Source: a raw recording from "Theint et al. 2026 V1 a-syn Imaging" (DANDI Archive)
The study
Thy1-jRGECO1a mice were injected in primary visual cortex (V1) with alpha-synuclein pre-formed fibrils, which seed aggregates, or a control solution, then imaged awake through a cranial window over the following months, as a model of Lewy body dementia.

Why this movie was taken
It is one of many recordings of spontaneous or grating-evoked activity, not chosen for what it shows. Awake head-fixed mouse 15, 6 months after injection; fibrils or control is not stated. Two-photon imaging of upper-layer V1. The red calcium indicator jRGECO1a brightens in neurons and their processes when they fire; it does not report aggregates. Left: fluorescence. Right: the same field as dF/F over each pixel's 30th percentile, black 0% to white +60%; faint flickering grain is photon noise. By protocol, gratings in one of 8 directions are shown for 1 s to the opposite eye, with 3 s gray between; onsets and directions are not in the file. 150 frames, 0.4 s apart (4 raw frames averaged, so brief events are blurred), 0 to 59.6 s; 1.1 µm per pixel. Rigidly aligned; depth motion and bleaching uncorrected; the view may be rotated or mirrored.

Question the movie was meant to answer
How does cortical alpha-synuclein pathology affect visually evoked neuronal activity in V1?

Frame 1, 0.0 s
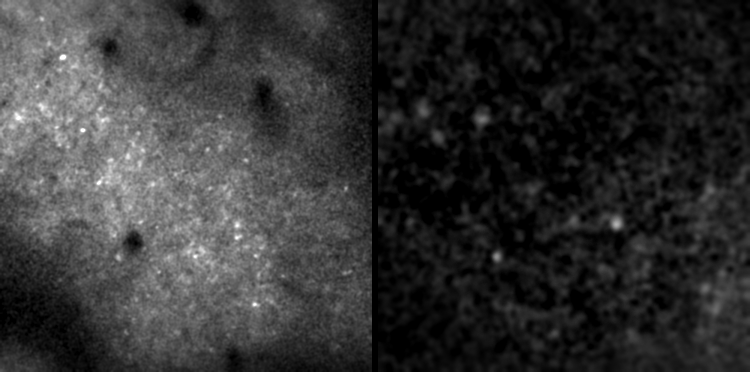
In this patch of upper-layer visual cortex in an awake mouse, roughly 0.4 mm across, excitatory neurons carry jRGECO1a, as is typical of Thy1 lines. When a neuron fires, calcium enters through voltage-gated channels, binds the indicator and brightens it; as pumps clear the calcium the signal falls quickly, with half-decay times of about 110 to 180 ms in V1 of Thy1-jRGECO1a lines [PMC6181368]. In healthy V1, a drifting grating drives neurons tuned to its direction, while local inhibition and behavioural state set how strongly they respond. The experiment asks whether alpha-synuclein aggregates, which can disturb presynaptic release and neuronal excitability, change those responses. This mouse's treatment is unknown, and aggregates are not labelled.

The network is mostly quiet now. Fine-grained resting fluorescence comes mainly from neuropil, the mesh of dendrites and axons, with few distinct cell bodies. Round dark gaps are probably unlabelled blood vessels, and the broad dark corner may lie beneath a larger one. The tiny bright puncta could be processes or indicator stored in lysosomes, as reported in these lines [PMC6181368], so their brightness alone does not mean firing. Only a handful of sites exceed baseline in dF/F, each soma-sized or smaller, alongside a weak diffuse rise at one edge of the neuropil. This suggests sparse activity, but one frame cannot separate spontaneous from grating-evoked firing.

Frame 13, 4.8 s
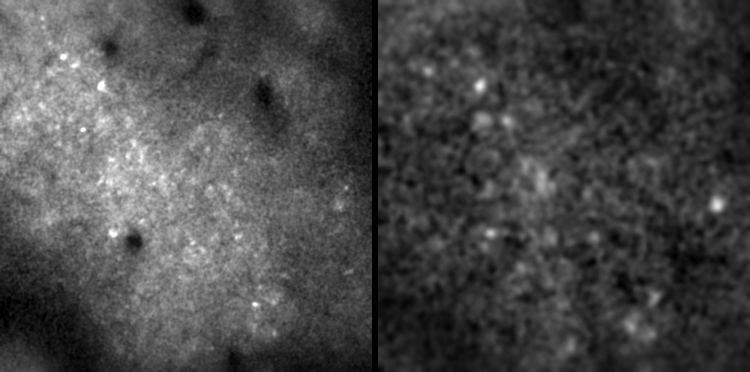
The network moves from sparse, rotating firing to two brief, wider recruitments. At first only a few soma-sized sites are active at once, and the membership changes; a cluster at one edge stays raised to about 1.6 s, then fades. At 2.4 to 2.8 s neuropil dF/F climbs to about 8 to 9% across the field as several cells flare, and both subside by 3.2 s. One site active at 0.0 s goes quiet, returns at 4.0 s and is still raised at 4.8 s, when several other cells join and the neuropil rises again, to about 12%.

Because neuropil sums calcium in many dendrites and axons, its rises suggest shared input, probably thalamic or local recurrent drive, or a change in arousal. A grating could cause either rise, but without onsets a spontaneous event fits equally well. At 4.8 s the fine puncta lose about a tenth of their contrast, so a depth shift probably adds to the diffuse part of the second rise, though not easily to the scattered, strongly brightened cells. At 2.4 to 2.8 s the puncta keep their contrast, so that rise is more likely calcium. With treatment unknown, this cannot be tied to pathology.

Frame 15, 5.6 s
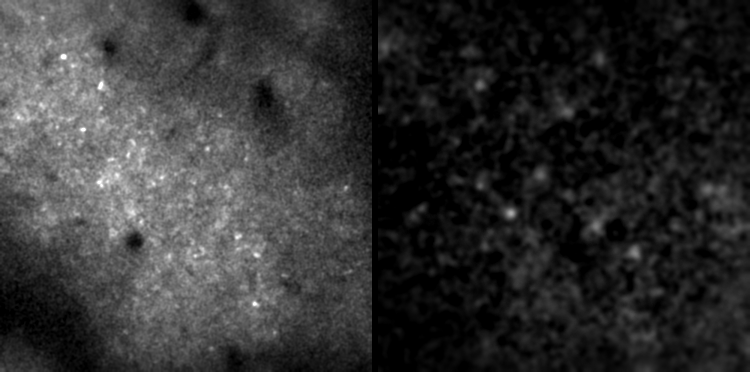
The recruitment is brief, and different neurons take part at successive moments. At 5.2 s the neuropil is still raised, but a new group near the field's centre brightens, including one neuron stronger than any of its neighbours, while most of the cells prominent at 4.8 s fade. By 5.6 s the diffuse signal has collapsed and only a few weak cells remain. One cell bright at 4.8 s dims stepwise over the two frames, as expected if firing stops and pumps clear its calcium. One of the newly active central cells stays clearly raised, perhaps because it fired later or longer.

The staggered timing suggests that shared drive reaches cells with different thresholds, tuning or local inhibition, though 0.4 s sampling cannot show a travelling wave. Withdrawal of input could end the neuropil rise, but its abrupt, field-wide loss, with small dark spots newly visible in the fluorescence, makes a depth shift a stronger possibility than before. Neither reading identifies a grating response.

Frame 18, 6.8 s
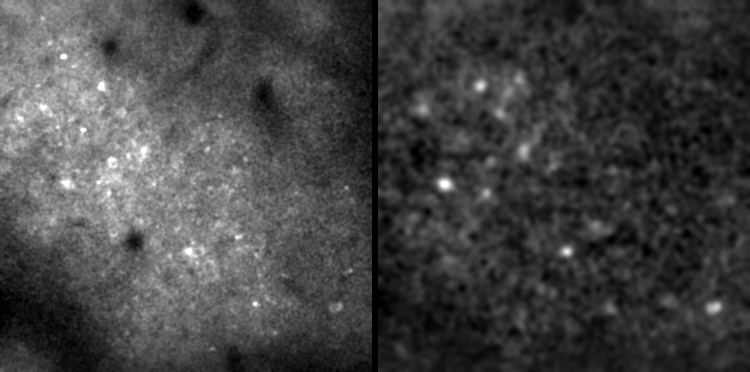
Firing passes to a largely different set of neurons as the network is broadly recruited again, now including the patch that was nearly silent at 5.6 s. The central cell lingers to 6.0 s and is gone by 6.4 s, while a cell across the field peaks sharply at 6.0 s and fades within two frames, as expected for a short burst followed by calcium clearance. At 6.4 s several nearby neurons rise together and neuropil dF/F climbs to about 9%, then 10% at 6.8 s. By 6.8 s one of a bright pair has faded, a cell barely raised before is now the strongest, and a compact neuron beside a ring-like soma flares.

Neighbours may share local input, and the staggered turnover argues against one synchronous volley. The neuropil also rose at 2.4 to 2.8 s, exactly one 4 s grating cycle earlier, which makes grating drive plausible; the rise at 4.8 s lies between the two and needs another cause.

The ring-like somata now standing out are probably neurons whose indicator is excluded from the nucleus. Fine puncta keep nearly their usual contrast, unlike at 4.8 s, so real calcium rises explain most of these onsets better than cells returning to focus.

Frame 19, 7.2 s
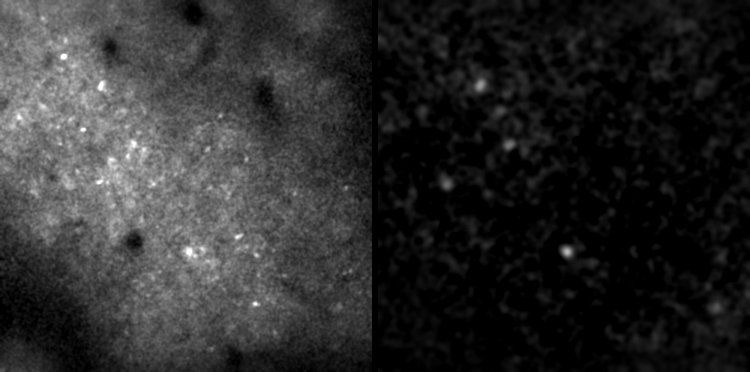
The broad recruitment ends within one 0.4 s step, probably because shared drive lapses and calcium clears. The strongest cell at 6.8 s drops to well under half its dF/F, a distant cell and most weaker neighbours nearly vanish, and neuropil dF/F falls from about 10% to 1% across the field, a loss of about a tenth of the tissue's fluorescence. The indicator is quick enough for this: half-decay times of 110 to 180 ms were measured in V1 of such mice [PMC6181368], so one step spans two or more half-lives.

A depth shift is not needed to explain it. The ring-like soma seen at 6.8 s is still in view, the same puncta remain in place, and their contrast gains little as the background dims. A small movement cannot be excluded.

Against that falling background, the neuron beside this ring dims only by about a quarter, suggesting that its calcium remains high, perhaps through continued firing. A spot beside a fading cell appears at a new position and is probably another neuron beginning to fire. The collapse alone shows neither inhibition nor which stimulus, if any, has ended.

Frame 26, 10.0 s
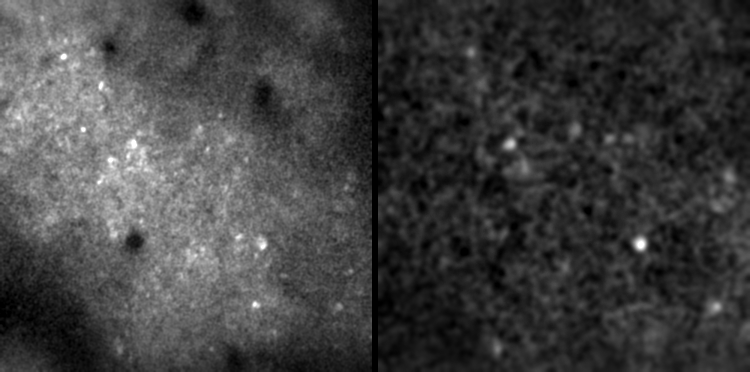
Activity narrows to a few strongly active neurons whose calcium outlasts the surrounding fluctuations. The strongest cell at 7.2 s is gone by 7.6 s, so if firing had kept its calcium high, that firing soon stopped. At 8.0 s many scattered cells brighten over only a small neuropil rise. One neuron jumps from barely raised to the top of the dF/F range, dips at 8.4 s and is back at the top at 8.8 s, when the neuropil is at baseline and most other cells have dropped. It then fades by 9.6 s, probably repeated spiking followed by calcium clearance.

Its close neighbour stays raised throughout and peaks as the first dips at 8.4 s and again at 9.6 s, suggesting separate firing. A distant neuron climbs in steps from 8.8 to 10.0 s, as if successive spikes add calcium faster than pumps remove it.

The neuropil is rising broadly again by 10.0 s, with the puncta softened by about a tenth, so a focus change probably contributes. Broad rises at 2.4 to 2.8 s, 6.4 to 6.8 s and now 10.0 s are roughly one grating cycle apart. Stimulus drive is therefore plausible but not yet established, because the strong rise at 4.8 s falls between them.

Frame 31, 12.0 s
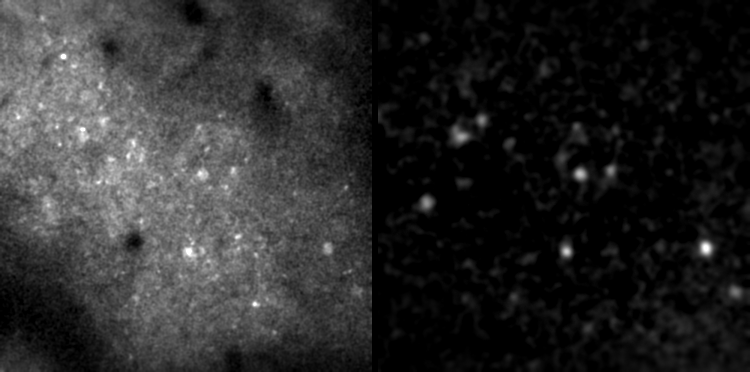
A broad rise in neuropil calcium peaks and then drains away while activity passes from neuron to neuron. Neuropil dF/F climbs to about 13% at 10.8 s, the highest so far. The strongest neuron at 10.0 s dims by 10.4 s as a neuron near the edge of the field peaks; that one stays bright to 10.8 s, then fades. Another flares at 10.8 s and is gone by 11.2 s, suggesting a short burst. Beside it, a branched patch brightens at 10.4 to 10.8 s, perhaps dendrites or several overlapping processes, before a compact cell at its margin peaks at 11.2 s. Local input could link them, but the order does not prove it.

The neuropil falls to about 5% at 11.6 s and to baseline across the field by 12.0 s. Puncta are soft at the peak and regain their contrast by 11.6 s, so depth motion probably inflates the peak; they change little from 11.6 to 12.0 s, so the last drop is better read as falling calcium. Several cells newly brighten at 12.0 s against this low background, favouring real firing, including one distant cell already raised at 11.6 s.

Peaks at 2.4 to 2.8 s, 6.8 s and 10.4 to 10.8 s keep a 4 s spacing, which strengthens the case for grating drive.

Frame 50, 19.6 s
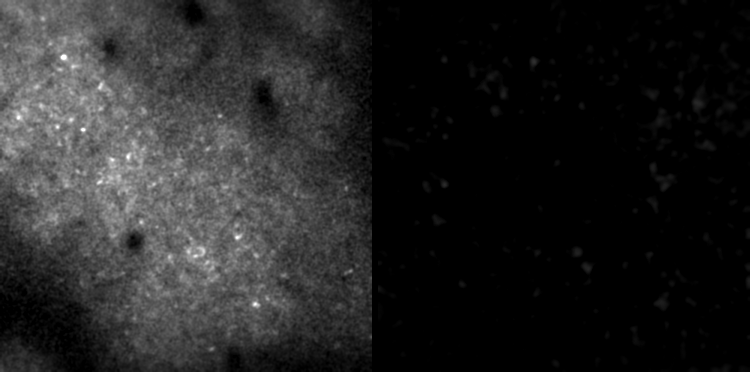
The network falls nearly silent twice, while one neuron is activated repeatedly amid otherwise changing membership. The neuropil keeps draining from 12.0 s and by 12.8 s tissue fluorescence is about a fifth below its 10.8 s peak, with almost no cell above baseline; at 13.2 s the neuropil is back up. One neuron active at 12.0 s, beside a ring-like soma, saturates at 12.4 s, is gone by 12.8 s, returns as one of the strongest sites at 14.4 s, with a second neuron, fades by 16.0 s and peaks again at 18.4 s. At 17.2 and 19.6 s the neighbouring ring is still in view while this site is dim, and at 14.4 and 18.4 s both are visible side by side, so repeated bursts explain it better than focus.

Its activity at 6.8, 14.4 and 18.4 s fits multiples of the 4 s grating cycle, and the neuropil rises at 14.4 and 18.4 s as well; the burst at 12.0 to 12.4 s does not fit and was probably spontaneous.

By 19.6 s almost no cell exceeds baseline and the neuropil is below it across the field. Puncta keep their contrast in both lulls, so shared input probably lapsed, perhaps with a change in arousal. This quiet cannot be attributed to pathology.

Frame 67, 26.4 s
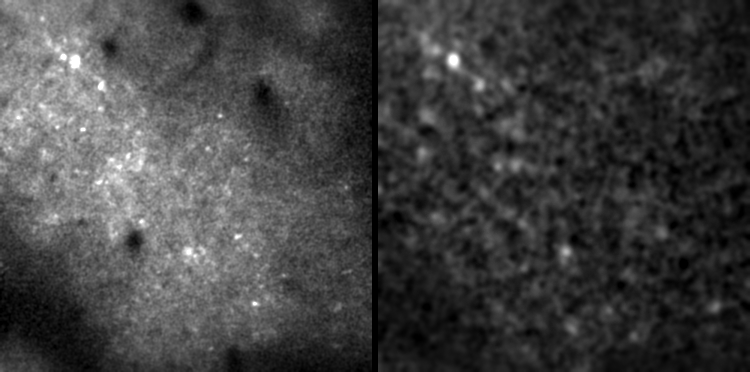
The network recovers from its quiet state, first through a few rotating neurons and then through two broad rises in neuropil calcium, the second with a very strong burst. Three separated cells are active at 20.8 s over a still-dark background. The neuropil rises at 22.0 to 22.4 s with a different leading neuron, drains to a brief field-wide lull at 24.4 s with only about three cells raised, and is up again across most of the field at 26.4 s.

The strongest neuron now saturates the dF/F range. It was not raised at 25.2 s, when a close neighbour was active instead. A thin raised line joins it to a small spot, probably a dendrite filling with calcium as spikes propagate back from the soma. The neuron beside the ring-like soma is raised at 22.4 s and again now, with the ring in view.

Puncta stay fully sharp in both rises, so calcium explains them better than focus. The two rises are one grating cycle apart and continue the spacing of those near 6.8, 10.8, 14.4 and 18.4 s, and the neuron beside the ring keeps the same rhythm. Grating-paced drive is now the likeliest explanation, although onsets are not recorded.

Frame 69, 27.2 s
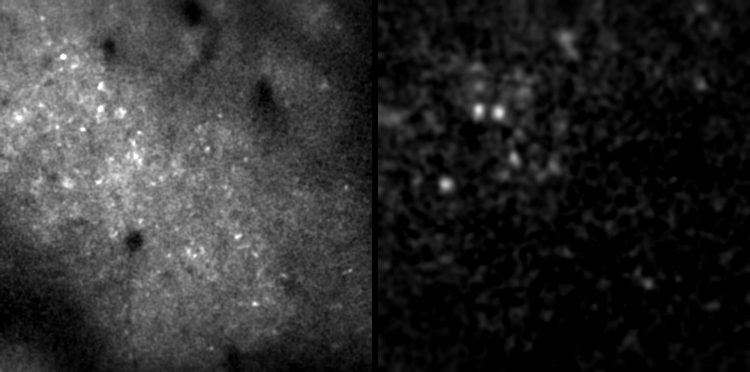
Firing passes to a different local group as the broad recruitment ends. The neuron that saturated at 26.4 s dims at 26.8 s and is gone by 27.2 s, as expected when a burst stops and pumps clear its calcium. The thin line beside it is already lost at 26.8 s, while the spot at its far end fades more slowly. The dendrite reading still fits, but the spot could instead be a separate process or cell.

Several neurons start to rise at 26.8 s, before the neuropil falls. Two of them are stronger at 27.2 s, and a third, next to one of these, appears only then. Their gain against a falling background favours real firing, probably from local input or different response delays.

The neuropil drops below baseline across much of the field at 27.2 s, perhaps as shared input lapses. Crisper vessel edges leave room for some depth shift, but the site beside the still-visible ring-like soma dims in steps, suggesting that its firing has stopped.

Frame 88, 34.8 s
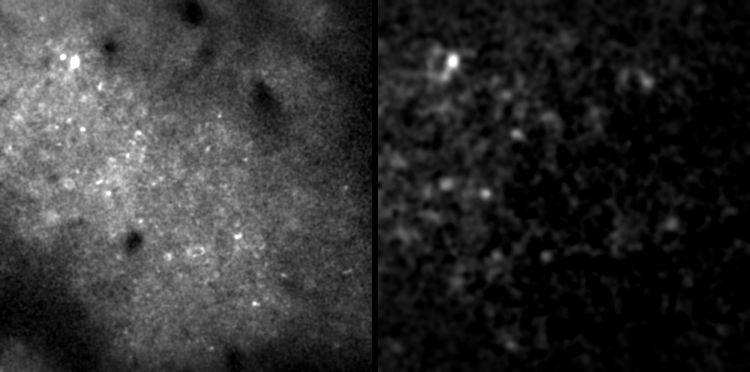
Activity keeps passing among neurons, and some return several seconds apart, over a neuropil that rises modestly once per grating cycle. After the lull, one neuron appears at 28.4 s, saturates at 28.8 to 29.2 s, is weaker at 29.6 s, silent at 31.2 s, back at 33.6 s and gone again at 34.8 s. Another, near the dark corner, is active at 28.4 and 32.4 s. At 31.2 to 31.6 s a different neuron saturates the dF/F range without any new neuropil rise; it has subsided by 32.4 s, consistent with a strong local burst, then calcium clearance.

The neuron now strongest was already weakly raised at 32.4 and 33.6 s and clearly so at 34.4 s, suggesting mounting firing. Its neighbour outshone it at 33.6 s. A faint loop now beside it looks too large for one soma and may be active processes.

Neuropil rises at 30.4 s and again at 34.4 to 34.8 s, the second mainly around this neuron, with puncta fully sharp, so a depth shift is an unlikely cause. Together with the rises at 22.0 to 22.4 s and 26.4 s these are about 4 s apart, which makes grating-paced drive more likely; smaller rises, as at 29.2 s, and many single-cell bursts fall outside that rhythm.

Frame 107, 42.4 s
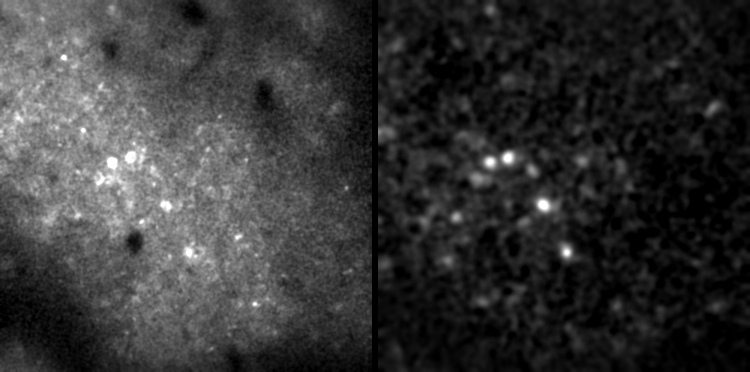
The network alternates between near-silence and brief recruitment on a 4 s rhythm, with largely different neurons leading each time. The neuron strongest at 34.8 s is silent by 36.0 s; two others saturate at 36.4 s, and almost no cell exceeds baseline at 37.2 s. At 38.0 to 38.8 s scattered cells and the neuropil rise together, suggesting shared input. The neuropil has subsided by 40.0 s, when one central neuron saturates the dF/F range; it is dim at 41.2 s and strong again at 42.4 s, consistent with two bursts separated by calcium clearance.

At 42.4 s it is joined by two adjacent neurons and by the repeatedly active neuron, which lies beside a dim but visible ring-like soma. Their filled, intense somata, against only a modest neuropil rise, favour firing over refocusing. Puncta keep the same contrast in the lulls and the rises, so depth motion explains little of the alternation.

The lulls at 37.2 and 41.2 s and the rises at 38.4 and 42.4 s are each 4 s apart and continue the spacing seen since 22.0 s, which makes grating drive probable. Changing directions could recruit different tuned cells, though the unrecorded directions leave that a guess and much firing still occurs between rises.

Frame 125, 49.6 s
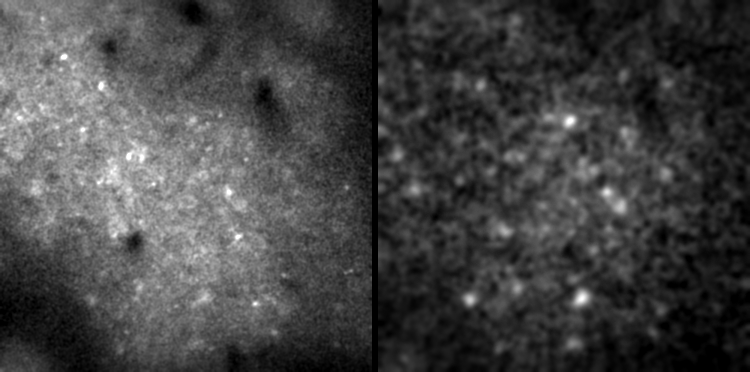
The network falls into its deepest lull so far, recovers, and is then broadly recruited with a different set of leading neurons. The two adjacent neurons and the central neuron that fired strongly at 42.4 s are silent by 43.6 s. At 44.4 s no cell is clearly above baseline and tissue fluorescence is about 14% below its usual level; it recovers within 0.4 s. Isolated cells then flare over near-baseline neuropil, including one near the dark corner at 44.8 s, one that saturates at 45.2 s and another in mid-field at 46.0 s. The ring-like soma is in view at 43.6 s while its active neighbour is dim, supporting a stop in that neuron's firing.

At 46.4 to 46.8 s the neuropil rises across the field and the neuron beside the ring brightens with it, 4 s after 42.4 s; both have faded by 47.2 s. This keeps the grating rhythm.

At 48.0 s three scattered neurons saturate as the neuropil rises again, so strong firing accompanies this rise rather than following it. By 49.6 s, with neuropil dF/F near 10%, yet other neurons stand out. This longer event is off the 4 s rhythm, so arousal or spontaneous drive probably contributes. Puncta soften by 10 to 20% at 49.2 to 49.6 s and the ring blurs, so depth motion inflates the last part.

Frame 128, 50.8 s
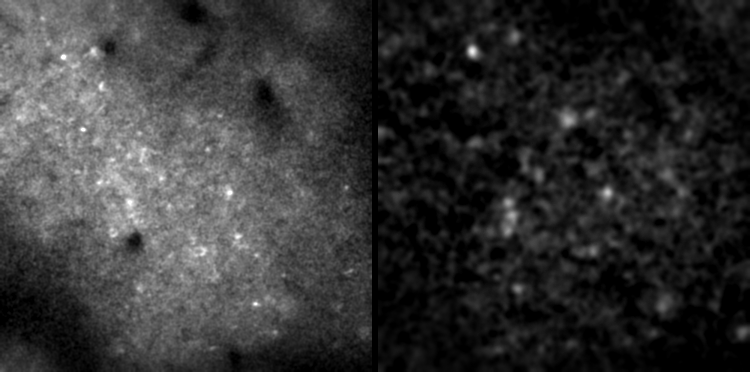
The broad recruitment subsides, leaving a raised background in which a few neurons fire in turn. At 50.0 s neuropil dF/F drops from about 10% to 6% and one of the two strongest neurons dims, while the other stays bright, then weakens by 50.4 s. One member of an adjacent pair stays raised throughout as its partner fades, suggesting different firing in close neighbours. A central neuron flares at 50.0 s, and another, near a vessel-like gap, at 50.4 s; both then fade, as expected of short bursts followed by calcium clearance.

As the second dims, an elongated patch beside it rises by 50.8 s, perhaps a neighbouring cell or dendrites. Farther away, one neuron peaks at 50.4 s before a neighbour beside another vessel becomes the field's strongest.

The neuropil does not return to baseline but holds at 4 to 6% through 50.8 s. The rise due at about 50.4 s on the 4 s rhythm may be hidden in this decline, so the rhythm is neither supported nor refuted here. A ring-like soma, possibly the one followed earlier, sharpens as the neuropil falls, and puncta contrast fluctuates, so depth motion probably contributes. The staggered peaks do not identify a grating response.

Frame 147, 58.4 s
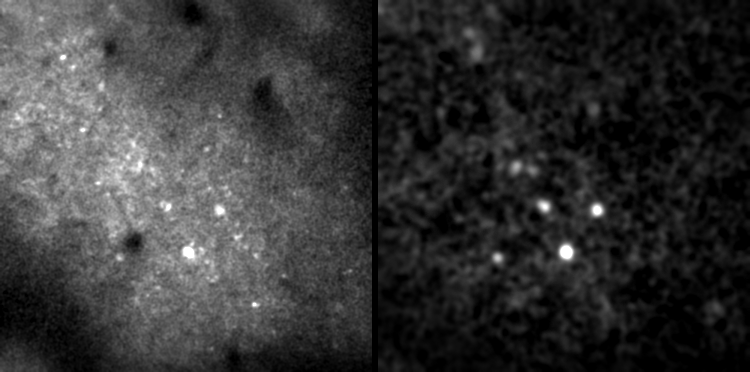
The network drops into a lull, is recruited broadly twice more, 4 s apart, and ends with a few neurons firing very strongly. At 52.0 s about a dozen cells are weakly raised over neuropil at or below baseline, and by 53.2 s only a few remain. At 54.4 s neuropil dF/F climbs to about 9% across most of the field as neurons saturate the range and the neuron beside the ring-like soma joins, suggesting shared input. Nearly everything is quiet at 56.0 s.

From 55.2 s the focal plane probably shifts: fine puncta lose up to a quarter of their contrast while overall fluorescence is ordinary, and they recover only gradually by about 58 s. Some of the quiet at 56.0 s may therefore be cells out of focus. Two sites return at 57.2 s: one beside a vessel, strongest at 50.8 s, and one near the field's edge, raised at 54.4 s and bright to 55.6 s.

By 58.4 s three other compact somata dominate over a modest neuropil rise. The strongest is the neuron beside the ring-like soma; the ring was in view at 57.2 s while this site was dim, favouring a strong new burst over refocusing. Its return at 54.4 to 54.8 s and 58.4 s, together with the neuropil rises at 46.4, 54.4 and 58.4 s, fits the grating cycle, so these recruitments are probably visually driven. This says nothing about pathology.

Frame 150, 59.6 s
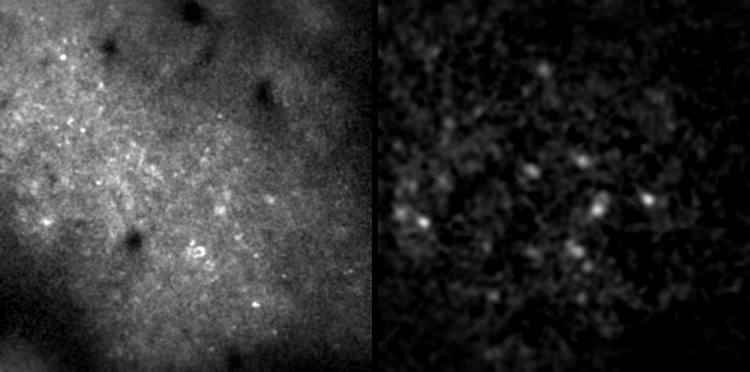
The strong bursts give way to staggered firing, and one neuron fires again within a second. Of the three neurons dominant at 58.4 s, one is nearly silent by 58.8 s, while the one beside the ring-like soma dims in steps and is weak by 59.2 s. The third drops at 58.8 s, then saturates the dF/F range at 59.2 s, suggesting a second burst before it fades again. A faint line from it toward the ring's site may be a dendrite filling with calcium.

In a small cluster active at 58.8 s, one neuron strengthens while its neighbours fade, suggesting different local drive or inhibition. A neuron near the field's edge stays raised from 58.8 s, and another stands out only at 59.6 s.

At 59.6 s the ring-like soma itself brightens to about 30% dF/F as its neighbour fades. Fine puncta do not sharpen in this step, so the ring neuron is probably firing in its own right rather than coming into focus. The recording ends with sparse, shifting ensembles after a recruitment that kept the 4 s grating rhythm; without directions or treatment, neither tuning nor pathology can be inferred.

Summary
In this patch of awake V1, neurons fire sparsely, and their calcium rises and clears while the leading cells keep changing. The neuropil, which sums calcium in many dendrites and axons, rises by about 5% for roughly 0.8 s every 4 s: near 2.4, 6.4, 10.4, 14.4, 18.4, 22.0, 26.4, 30.4, 34.4, 38.4, 42.4, 46.4, 54.4 and 58.4 s; the one due near 50.4 s is buried in an earlier event. The 4 s period is the strongest rhythm in the recording and matches the grating cycle. It is absent from a black-screen recording of the same mouse, so most of these rises are probably visually driven. About 44% of the 120 most active sites follow the same rhythm beyond chance, against 4% in that black-screen recording.

Other events are off the rhythm, as at 4.8 and 48.0 to 49.6 s, and probably reflect arousal or spontaneous input, partly inflated by depth motion. Different neurons lead in successive episodes: one saturates the dF/F range at 26.4 s, a central neuron and two neighbours dominate at 42.4 s, and another scattered group is active at 59.6 s. The network falls nearly silent at 12.8, 19.6, 24.4, 37.2 and, most deeply, 44.4 s. Puncta keep their contrast in these lulls, so they are probably real drops in calcium. Depth motion is clearest at 4.8, 10.0 to 10.8, 49.2 to 49.6 and 55.2 to 57.6 s.

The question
This movie answers only the first part of the question. V1 here probably still responds to gratings, in the neuropil and in many cells. It is not evidence for or against an effect of alpha-synuclein: the treatment is unknown, aggregates are unlabelled, and there is no earlier session. Gratings movies from three other mice of unstated treatment also carry a strong component near 4 s, so its presence is not diagnostic. Without onsets and directions, latency, tuning and trial reliability cannot be measured, and sparse activity can occur in healthy V1. An answer needs stimulus-aligned responses from many fibril and control mice, with motion and indicator expression checked.

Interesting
1. A neuron beside a ring-like soma is active at the rhythm's phase in 10 of 15 cycles (including 6.8, 14.4, 18.4, 26.4, 42.4 and 58.4 s) and strongly outside it only once, at 12.0 to 12.4 s. The ring stays in view during many of these bursts, so these are two neighbouring cells and not one site changing focus; confidence in real bursts is high. It may respond to many directions, or its misses may mark non-preferred ones. Stimulus times would test tuning.

2. Close neighbours may fire together (42.4 s) or separately (50.0 to 50.4 s). This could reflect changing local input, inhibition or different tuning. The differences are clear, but confidence in any mechanism is low. Repeated directions, correlations after neuropil and motion correction, and inhibitory-cell imaging would test it.

3. The neuropil follows the grating rhythm more regularly than the count of active cells does, as other work found neuropil responses to gratings more reliable than somatic ones [PMC5519560]. Strong somata also appear without a new neuropil rise (31.2 s). Shared input and local firing may be partly separable; confidence is moderate. Faster imaging with a calcium-insensitive reference, pupil and running records, and labelled thalamic axons could identify the source.

